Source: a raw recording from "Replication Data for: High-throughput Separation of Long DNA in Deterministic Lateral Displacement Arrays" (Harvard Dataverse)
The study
The authors pump purified, dye-stained DNA of different lengths through PDMS micropillar arrays (deterministic lateral displacement, a passive method meant to sort by size) and record where across the channel it travels as length, concentration and pressure change. There are no cells or enzymes.

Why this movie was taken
It is one of many single-condition recordings used to compare lateral positions at the array outlet. Here the sample is 5 kbp fragments at 327 µg/mL, the higher of two concentrations, at a listed 10 mbar (mean speed in the gaps about 58 µm/s). Sample enters along one side, next to DNA-free buffer; running buffer is 5x TE with 3% beta-mercaptoethanol plus Pluronic, at 22 C. Flow is inferred to run bottom to top. Grey is widefield fluorescence of DNA stained with an intercalating YOYO dye; pillars are unstained (pitch about 18 µm, gaps 2.8 µm, row shift 1/50). 10x, 1.6 µm/pixel, single panel. 220 consecutive frames 101.7 ms apart (100 ms exposure), an excerpt from 18.82 to 41.10 s of a 60 s recording; when flow started is unknown. Slight smoothing, one fixed contrast, gamma 0.7; brightness is not comparable with other movies. Individual molecules are not expected to be resolved.

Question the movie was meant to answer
Where across the array does 5 kbp DNA lie at the outlet under this condition, and does that distribution change over time?

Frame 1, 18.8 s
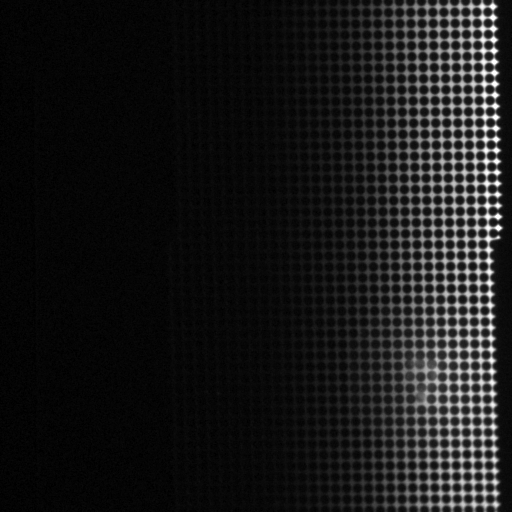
The system is a crowded solution of purified 5 kbp DNA, flowing past unstained pillars with DNA-free buffer alongside. Each molecule is a flexible chain about 1.7 µm long, and YOYO fluorescence reports how much DNA occupies the gaps. At rest it should coil to roughly half a micrometre, near but probably below the array's estimated 0.6 µm cutoff. Coils below the cutoff zigzag with the flow, while larger ones are bumped along the tilted pillar columns. Shear can stretch coils, and at 327 µg/mL neighbouring coils probably touch or overlap, so DNA may also alter viscosity and flow. The experiment asks whether these effects change where the DNA exits.

DNA is already established along the whole visible length, concentrated beside one side wall and thinning gradually over about 15 to 20 pillar columns to almost none. If flow runs as inferred, the columns lean away from this wall downstream, so bumped DNA should move off it. The DNA's position therefore suggests mostly zigzag transport, assuming it entered on this side, with diffusion and dispersion probably broadening the edge. The gradient looks smooth, without bands or swirls. Several pillars glow in one hazy patch; the same pillars glow when dilute DNA is run through this device, so they probably mark poorly bonded pillars that let solution under or over them, rather than DNA stuck during this run. A single frame cannot show whether the distribution is steady.

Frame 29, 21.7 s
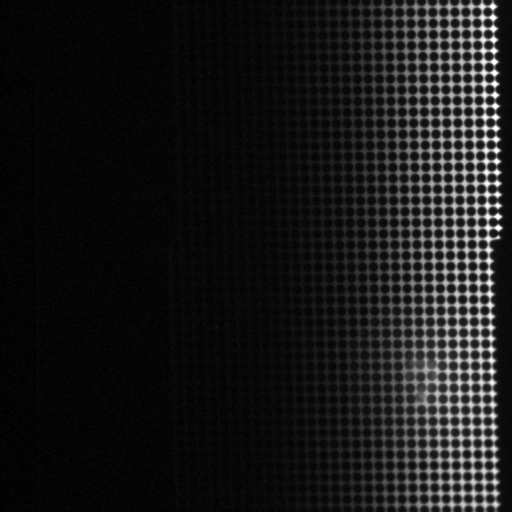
The solution is visibly flowing. In the nearly DNA-free lanes about 25 columns from the wall, a faint fluorescent speck, probably a long DNA molecule or small aggregate, travels about 105 µm in 2.9 s, roughly 37 µm/s, in the inferred downstream direction. Inside the stream, faint unevenness in the DNA drifts the same way at roughly 25 to 40 µm/s, so the DNA there has advanced only about four to six pillar rows. Incoming DNA closely matches what leaves: the stream stays densest beside the wall and fades over the same columns, while the eighth to tenth columns lose just over 1% of their fluorescence downstream. Free 5 kbp coils probably diffuse only a few micrometres in this time, so the broad edge must have developed upstream or earlier.

No large bands or waves of DNA concentration appear, so any coil overlap is not visibly disturbing the flow here. The hazy patch stays fixed across the same pillars, as a defect in the device would, and unlike an aggregate carried by the stream. The DNA gradient continues around it without a visible wake.

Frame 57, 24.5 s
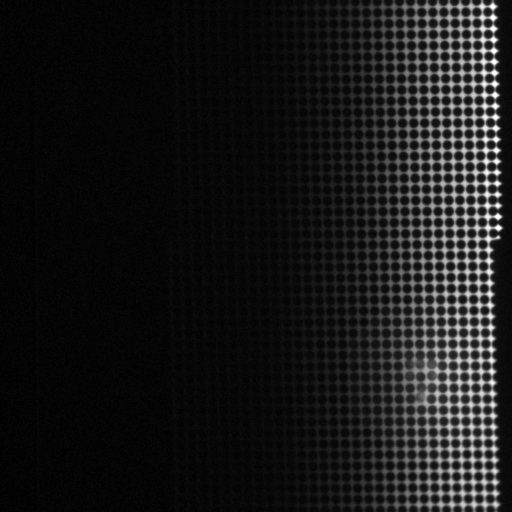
DNA keeps flowing through the array and the stream nearly holds its lateral distribution. The fluorescent speck in the outer lanes advances another 145 µm, about 51 µm/s, keeping to its lane between the tilted columns. It may be large enough to be bumped, although a zigzagging particle would also change lane only once in 50 rows. The slower DNA in the stream has moved about 140 to 230 µm since the first frame, so this still samples only part of the visible length. Downstream, the eighth to tenth columns have dimmed by nearly 3%, a small but steady decline.

The wall offers a clue to transport mode. It runs parallel to the columns and then steps outward, where the array gains a column; DNA fills the new wall-side gaps immediately and stays bright there throughout. Fully bumped DNA would have kept to its own lane and left the new one depleted, so many coils probably follow the fluid into it, supporting zigzag transport. Flow just past the step may be slow enough for diffusion to fill the first gaps too. Even perfect bumping would displace DNA by only about one column over this view, so the broad profile mainly records upstream history.

The hazy patch remains fixed, and no concentration waves appear.

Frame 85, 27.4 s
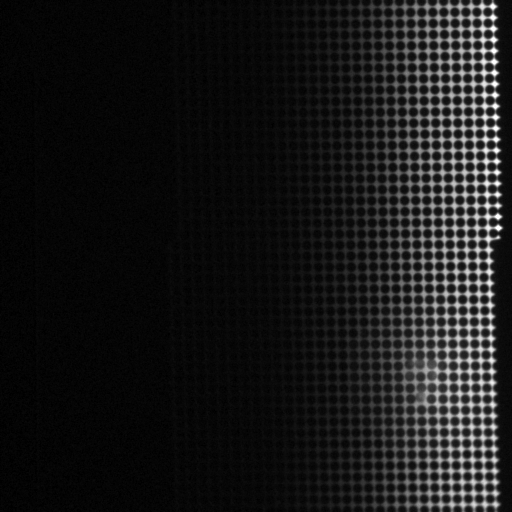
The DNA stream flows on with almost the same lateral profile, densest at the wall and fading over the same columns, but two small trends now rise above the flicker. Downstream, the eighth to tenth columns have dimmed by 4% since the first frame. Upstream, the dilute tail around columns 13 to 17 has brightened by about 1%, perhaps the first sign of slightly more DNA arriving there. The speck in the outer lanes moves at about 62 µm/s and a second one enters upstream. The stream itself, at about 25 to 40 µm/s, has moved roughly 215 to 340 µm since the first frame.

Rough estimates suggest why the edge is smooth. At that speed a coil spends about 0.4 to 0.7 s per row, long enough to diffuse more than 1 µm, beyond the 0.36 µm row shift. Diffusion could therefore carry coils between flow lanes and blur any bump-or-zigzag distinction. An isolated 5 kbp coil probably relaxes within milliseconds, so shear here should stretch it only weakly. Crowding would slow relaxation, but still no concentration waves appear. The fixed hazy patch has neither visibly grown nor shed material.

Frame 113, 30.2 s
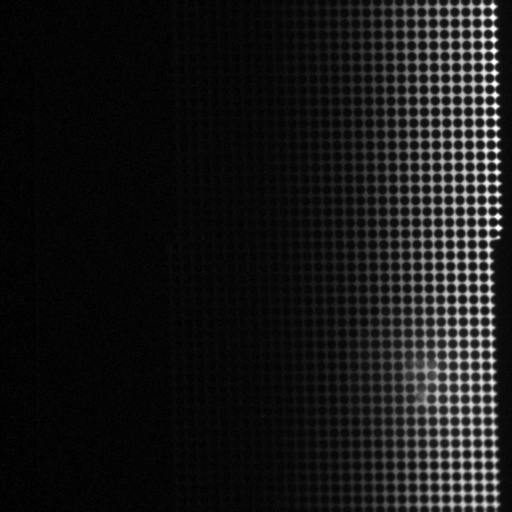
The DNA stream is slowly adjusting while its overall place stays the same, densest at the wall and fading over the same columns. Downstream, the eighth to tenth columns are now about 5% dimmer than at the start; upstream, the dilute tail is nearly 2% brighter. The stream has moved about 285 to 455 µm since the first frame, a third to a half of the visible length, while two specks in the outer lanes travel faster, at 52 and 58 µm/s.

Fluorescence in the third to fifth columns has changed by only about 1% under continued illumination, whereas stagnant stained DNA should bleach. Visible flow explains this: fresh molecules keep replacing those that leave. Bleaching on the way through the light could still contribute to the downstream dimming, but it cannot brighten the upstream tail, so some change in the arriving DNA is also likely.

The filled lane past the wall step still favours zigzag transport. A bumped coil would have to diffuse across roughly a lane, 18 µm, which probably takes more than a minute, unless the fluid just past the step is nearly stagnant. The DNA's wall-side position remains the other indirect evidence.

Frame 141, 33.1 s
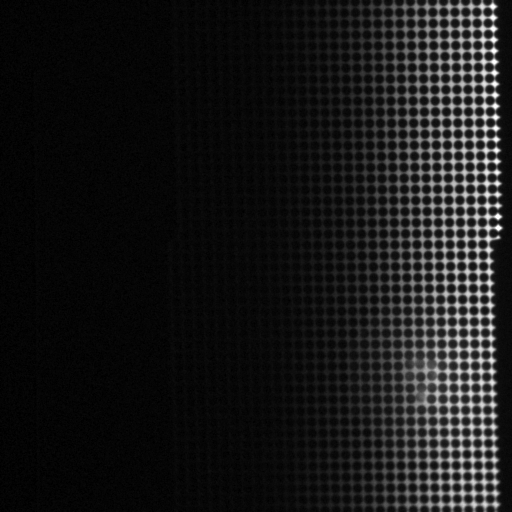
The DNA stream keeps its place at the wall, but its dilute edge continues to change slowly. Upstream, columns 13 to 17 are now about 3% brighter than at the start; downstream, the eighth to tenth columns are about 6% dimmer. In distance the change is slight: a contour of equal fluorescence in the intermediate columns has moved about 7 µm toward the wall downstream and under 2 µm outward upstream, well below one pillar pitch. The stream has moved roughly 355 to 570 µm since the first frame, so only about half of the DNA in view has been replaced. The outer lanes run faster; one speck leaves downstream and the other advances at 54 µm/s.

A uniform illumination dip would dim every column proportionately, which does not fit opposite changes in neighbouring columns. A slow change in the sample-to-buffer balance, arriving first upstream, fits the brightening better; the downstream dimming may be an earlier change leaving, or bleaching in transit. The patch stays fixed and no concentration waves appear, so crowding still causes no visible flow disturbance.

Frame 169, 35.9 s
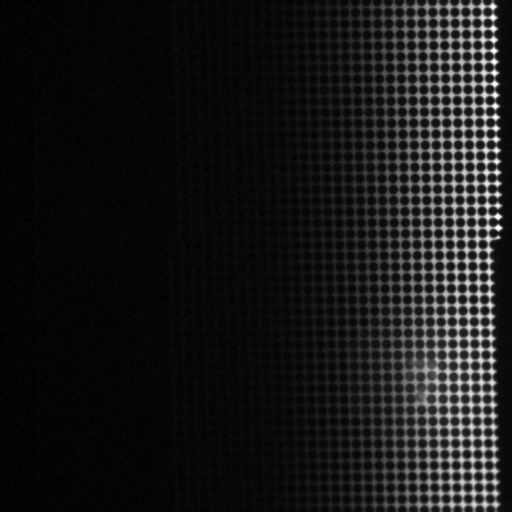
The DNA stream keeps flowing and stays densest at the wall, while the slow adjustment at its edge goes on. Columns 13 to 17 are now 4% brighter upstream and nearly 2% brighter midway, so the extra dilute DNA appears later farther downstream, as it should if the flow carries it. The downstream eighth to tenth columns are about 7% dimmer than at the start. The stream has moved about 430 to 680 µm, and a speck in the outer lanes advances at 59 µm/s.

The gradient may span two states of the solution. Estimates for where 5 kbp coils begin to overlap run from about 150 to over 300 µg/mL, the higher value scaled from about 100 µg/mL for λ DNA (PMC10893274). At 327 µg/mL the undiluted sample would be between just touching and about twofold crowded, and coils in the outer columns should move separately. Fluorescence shows no kink or band between these regions. With relaxation of milliseconds to tens of milliseconds, overlap this modest probably stores too little elastic stress to disturb the flow. The hazy patch stays fixed.

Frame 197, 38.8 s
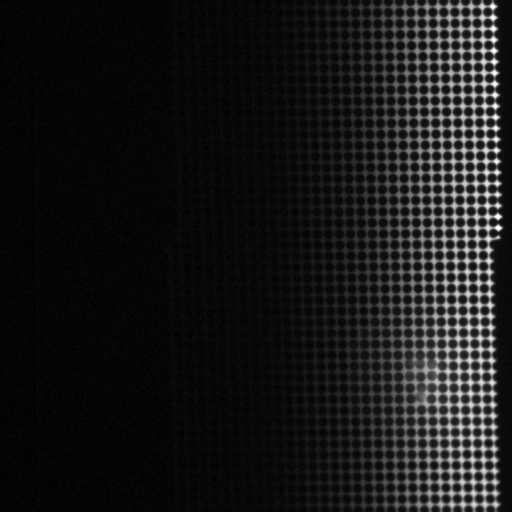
The DNA stream again stays densest at the wall, with its slow edge adjustment continuing. The dilute tail is now 5% brighter upstream and almost 3% brighter midway, while the eighth to tenth columns downstream are nearly 8% dimmer than at the start, a decline that is slowing. The stream has moved roughly 500 to 800 µm, so much but probably not all of the first DNA has been replaced; in the faster outer lanes a speck advances at 62 µm/s.

Diffusion can blur neighbouring flow lanes, but probably cannot build the whole edge. At roughly 1.7 µm²/s, a coil would need most of an hour to spread 100 µm, whereas the fade from dense to dilute covers about 180 µm once the display gamma is removed. In this device the same DNA, dilute and driven at 1000 mbar, fades over only about 65 µm, so broadening seems to grow when molecules spend longer in the array, although inlet balance and concentration also differ. Upstream mixing, dispersion around pillars, or coils bumped only part of the time may add to it. A single outlet profile cannot separate these without the inlet distribution. The hazy patch stays fixed, and no concentration waves appear.

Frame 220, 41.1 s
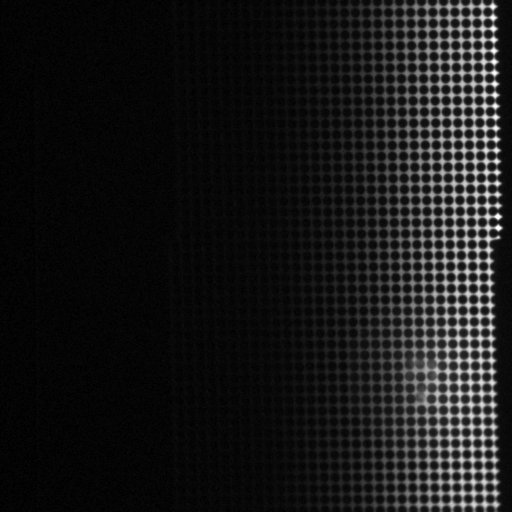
The DNA stream ends the excerpt close to where it began: 5 kbp molecules are densest at the wall and thin smoothly over about 15 to 20 columns. The small drift has persisted rather than recovered. The dilute tail around columns 13 to 17 ends about 5% brighter upstream and 3% brighter midway, and the eighth to tenth columns end about 8% dimmer downstream. Contours of equal fluorescence in the intermediate columns have moved by no more than about 7 µm, less than half a pillar pitch, so the outlet position itself has barely changed over 22 s.

The flow explains how much this can prove. DNA in the stream advances at about 25 to 40 µm/s, slower than the listed 58 µm/s in the narrow gaps because the solution also crosses wider spaces between pillars. That is roughly 560 to 890 µm since the first frame, about two-thirds to one whole visible length. The last speck leaves downstream after crossing the view at an average of about 58 µm/s in the DNA-poor lanes, following the tilted columns without changing lane.

The wall-side position still favours mainly zigzag transport, if the inferred inlet side is right. The patch stays fixed, and crowding produces no visible concentration waves.

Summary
This system is a pressure-driven solution of flexible 5 kbp DNA passing through pillars beside DNA-free buffer. Coils smaller than the array's critical size should zigzag with the fluid, and larger ones should be bumped along the tilted columns. At rest these coils are probably near or below the cutoff, and at 327 µg/mL the undiluted sample is probably between just touching and about twofold above overlap.

From 18.8 to 41.1 s DNA stayed densest beside the wall and thinned smoothly over about 15 to 20 columns. Flow is visible and runs in the inferred direction: faint unevenness drifts through the stream at roughly 25 to 40 µm/s, and specks in the DNA-poor lanes average 53 to 58 µm/s, so about two-thirds to all of the DNA in view was replaced. A slow drift accompanied this: columns 13 to 17 brightened by about 5% upstream and later midway, while the eighth to tenth columns dimmed by about 8% downstream. The hazy patch stayed fixed and no large concentration waves appeared. The wall-side position suggests mostly zigzag transport, while diffusion, dispersion and upstream mixing probably broaden the edge.

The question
The movie largely answers it. DNA lies against one side wall. With the display gamma removed, fluorescence falls to half about 140 µm (8 columns) from the wall and to a twentieth by about 300 µm (17 columns), with nearly 90% in the first 10 columns. The distribution is nearly but not perfectly steady over 22 s: contours in the intermediate columns shift by at most about 7 µm, less than half a pillar pitch, in opposite directions upstream and downstream. A change in arriving DNA probably brightens the tail; bleaching in transit may add to the dimming. This does not cover the whole 60 s recording or the start of flow. Saturated wall-side gaps and unmeasured illumination prevent exact concentrations. The inference that coils mainly zigzag remains indirect, because the inlet distribution is not shown.

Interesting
The hazy patch makes normally dark pillars glow. The same pillars glow in a dilute run, and at 1000 mbar a disc of pillars about 250 µm across lights up around them. Solution leaking past poorly bonded pillars is therefore likelier than DNA adsorbed in this run. Confidence is fairly high; focusing through the depth while changing pressure would test it.

The specks in the DNA-poor lanes may be long DNA or aggregates. The two brightest follow the tilted columns for 35 and 45 rows without changing lane, which suggests bumping, though a zigzagging particle changes lane only once in 50 rows. Confidence is low; tracking over a longer stretch would decide.

The gradient stays smooth from crowded to dilute solution. In longer λ DNA, waves appeared only at Deborah numbers of about 100 or more (PMC10603618). Here that number is probably below 1, so 5 kbp coils relax too fast to store enough elastic stress. Confidence is moderate; raising length, concentration or pressure separately would test it.

DNA near the wall drifts more slowly than in the outer lanes. Crowding may raise viscosity there, but the wall also slows flow, and dilute DNA shows part of the same slowing. Confidence is low; tracer beads in both streams would separate the two.

